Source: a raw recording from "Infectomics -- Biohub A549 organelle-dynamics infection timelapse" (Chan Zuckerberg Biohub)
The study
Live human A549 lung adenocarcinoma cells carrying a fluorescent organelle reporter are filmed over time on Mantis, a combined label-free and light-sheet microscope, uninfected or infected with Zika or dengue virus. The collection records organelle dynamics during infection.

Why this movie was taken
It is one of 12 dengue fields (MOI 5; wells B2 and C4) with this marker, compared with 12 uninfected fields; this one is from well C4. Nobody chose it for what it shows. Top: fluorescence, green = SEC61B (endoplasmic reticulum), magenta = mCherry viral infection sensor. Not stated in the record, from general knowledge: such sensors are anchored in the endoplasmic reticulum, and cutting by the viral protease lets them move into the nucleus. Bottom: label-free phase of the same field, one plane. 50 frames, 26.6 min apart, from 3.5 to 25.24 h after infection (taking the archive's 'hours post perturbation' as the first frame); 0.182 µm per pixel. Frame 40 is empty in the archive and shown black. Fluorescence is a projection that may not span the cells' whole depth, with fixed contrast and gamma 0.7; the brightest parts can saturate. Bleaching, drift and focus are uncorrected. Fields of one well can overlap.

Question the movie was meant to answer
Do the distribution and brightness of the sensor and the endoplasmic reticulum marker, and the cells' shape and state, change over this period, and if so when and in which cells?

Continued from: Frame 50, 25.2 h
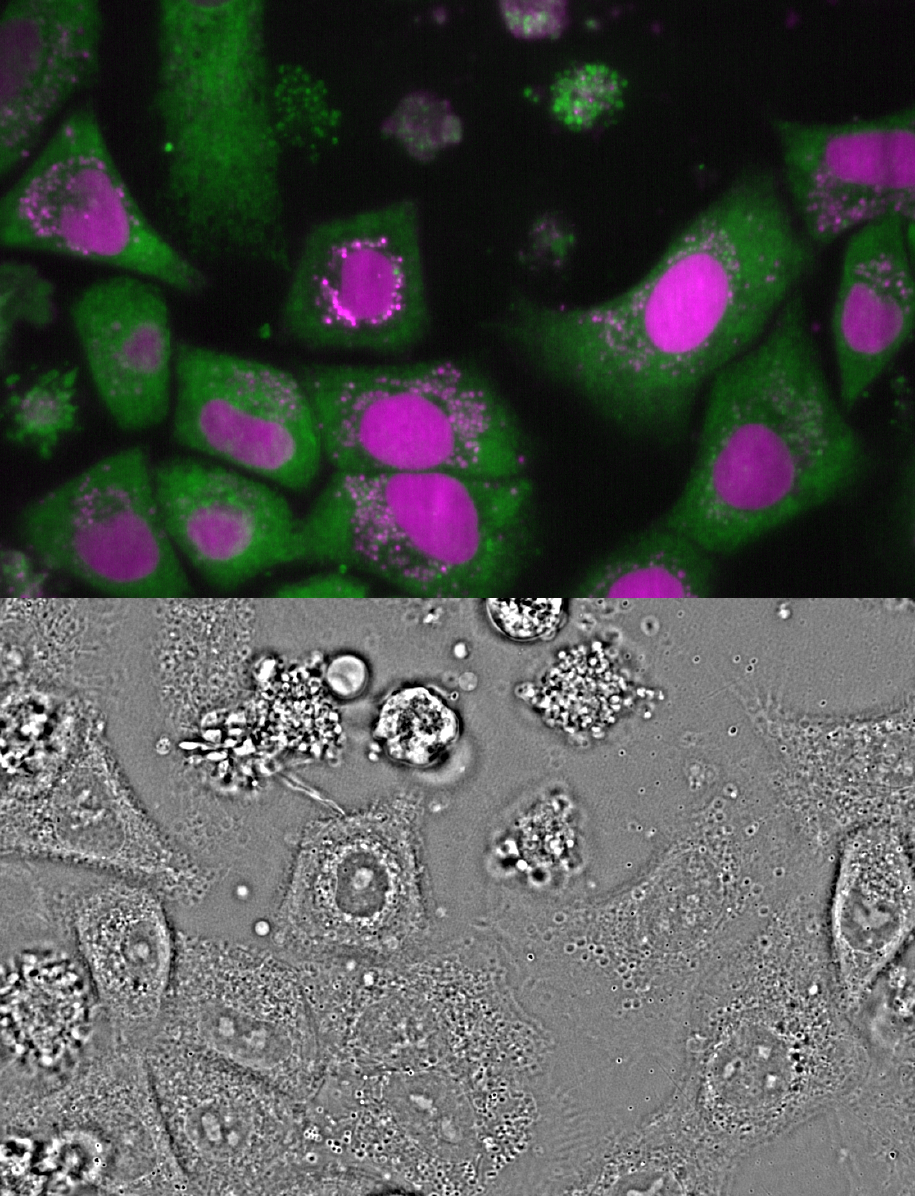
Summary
Dengue translates its polyprotein at the endoplasmic reticulum, and its protease should release mCherry if the sensor is the usual ER-anchored type (PMC9640912). At 3.5 h SEC61B fills spread, healthy-looking cells and the sensor sits mainly in cytoplasmic puncta. Nuclear sensor deepens from about 5.3 h in a central cluster, then in most reporter-bearing cells by 11 h. It peaks at about 11.5 to 14 h in most of the strongly labelled cells and then slips back, while the bright right-hand neighbour climbs to saturation by 15.0 h. These cells keep moving. One divides at 14.1 to 14.6 h, and two at the field edges (8.4 and 13.3 h) probably do. Death comes later: an upper-left cell is blebbed by 17.7 h and the central cell collapses at 19.0 to 19.5 h. More deaths follow from 19.9 h to the end, making about ten. Each collapse takes about one or two frame intervals, with shrinkage and blebbing that fit apoptosis followed by secondary necrosis, though no caspase marker confirms it. Most remaining attached cells still hold intact nuclei, cytoplasmic ER and abundant nuclear sensor at 25.2 h.

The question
Yes for the sensor and cell state. Sensor distribution clearly changes: compare 3.5, 7.9 and 19.5 h, with the central cell leading, the compact cell delayed and the abutting pair staying dark. In three uninfected fields nuclei stay darker than the cytoplasm throughout, and a second dengue field from the same well repeats the rise, so nuclear entry goes with infection. Cell state also clearly changes, with deaths from 17.7 h (19.5, 23.9 and 25.2 h); no blebbing deaths were seen in the uninfected fields over the later hours, where cells kept dividing. The uninfected fields share one well, so a well effect is not fully excluded. SEC61B keeps its broad cytoplasmic distribution until cells collapse, apart from transient crowding beside the nuclei of the two daughters. Its brightness falls to about half by 25.2 h, even in sensor-poor cells, against about 70% in uninfected fields: bleaching could explain much of this, and whether the excess is ER loss, thinning or focus is open. The darkness at 23.9 and 24.8 h is focal. Saturation hides the late increase in the two brightest nuclei.

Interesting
1. Death is poorly matched to nuclear sensor. Both sensor-poor pair members die, while the bright right-hand neighbour survives with the brightest nucleus. Infection in reporter-poor cells or bystander signals could explain this; imaging stress alone is unlikely, since uninfected cells filmed the same way survive, and a dengue field lacking the sensor also has deaths. I am confident of the mismatch, not its cause. Staining for dengue NS3 and cleaved caspase-3 would test it.

2. A sensor-positive cell divides, and its daughters regain nuclear sensor within about an hour. This probably reflects re-import of freed mCherry, so a daughter's signal may be inherited rather than newly produced. I am confident of the division, moderately of the mechanism. Adding a protease inhibitor just before mitosis would test it.

3. In the compact cell, scattered puncta draw into a perinuclear ring by about 12.8 h, and a granular ring in phase is clear by 19.5 h; both persist at 25.2 h. Uninfected cells also carry dense rings of puncta around dark nuclei, so the ring is not specific to infection. Lysosome clustering is possible, since mCherry persists in lysosomes (PMC3931630). The pattern is clear, but its identity is a guess. LAMP1 labelling and nocodazole would help.

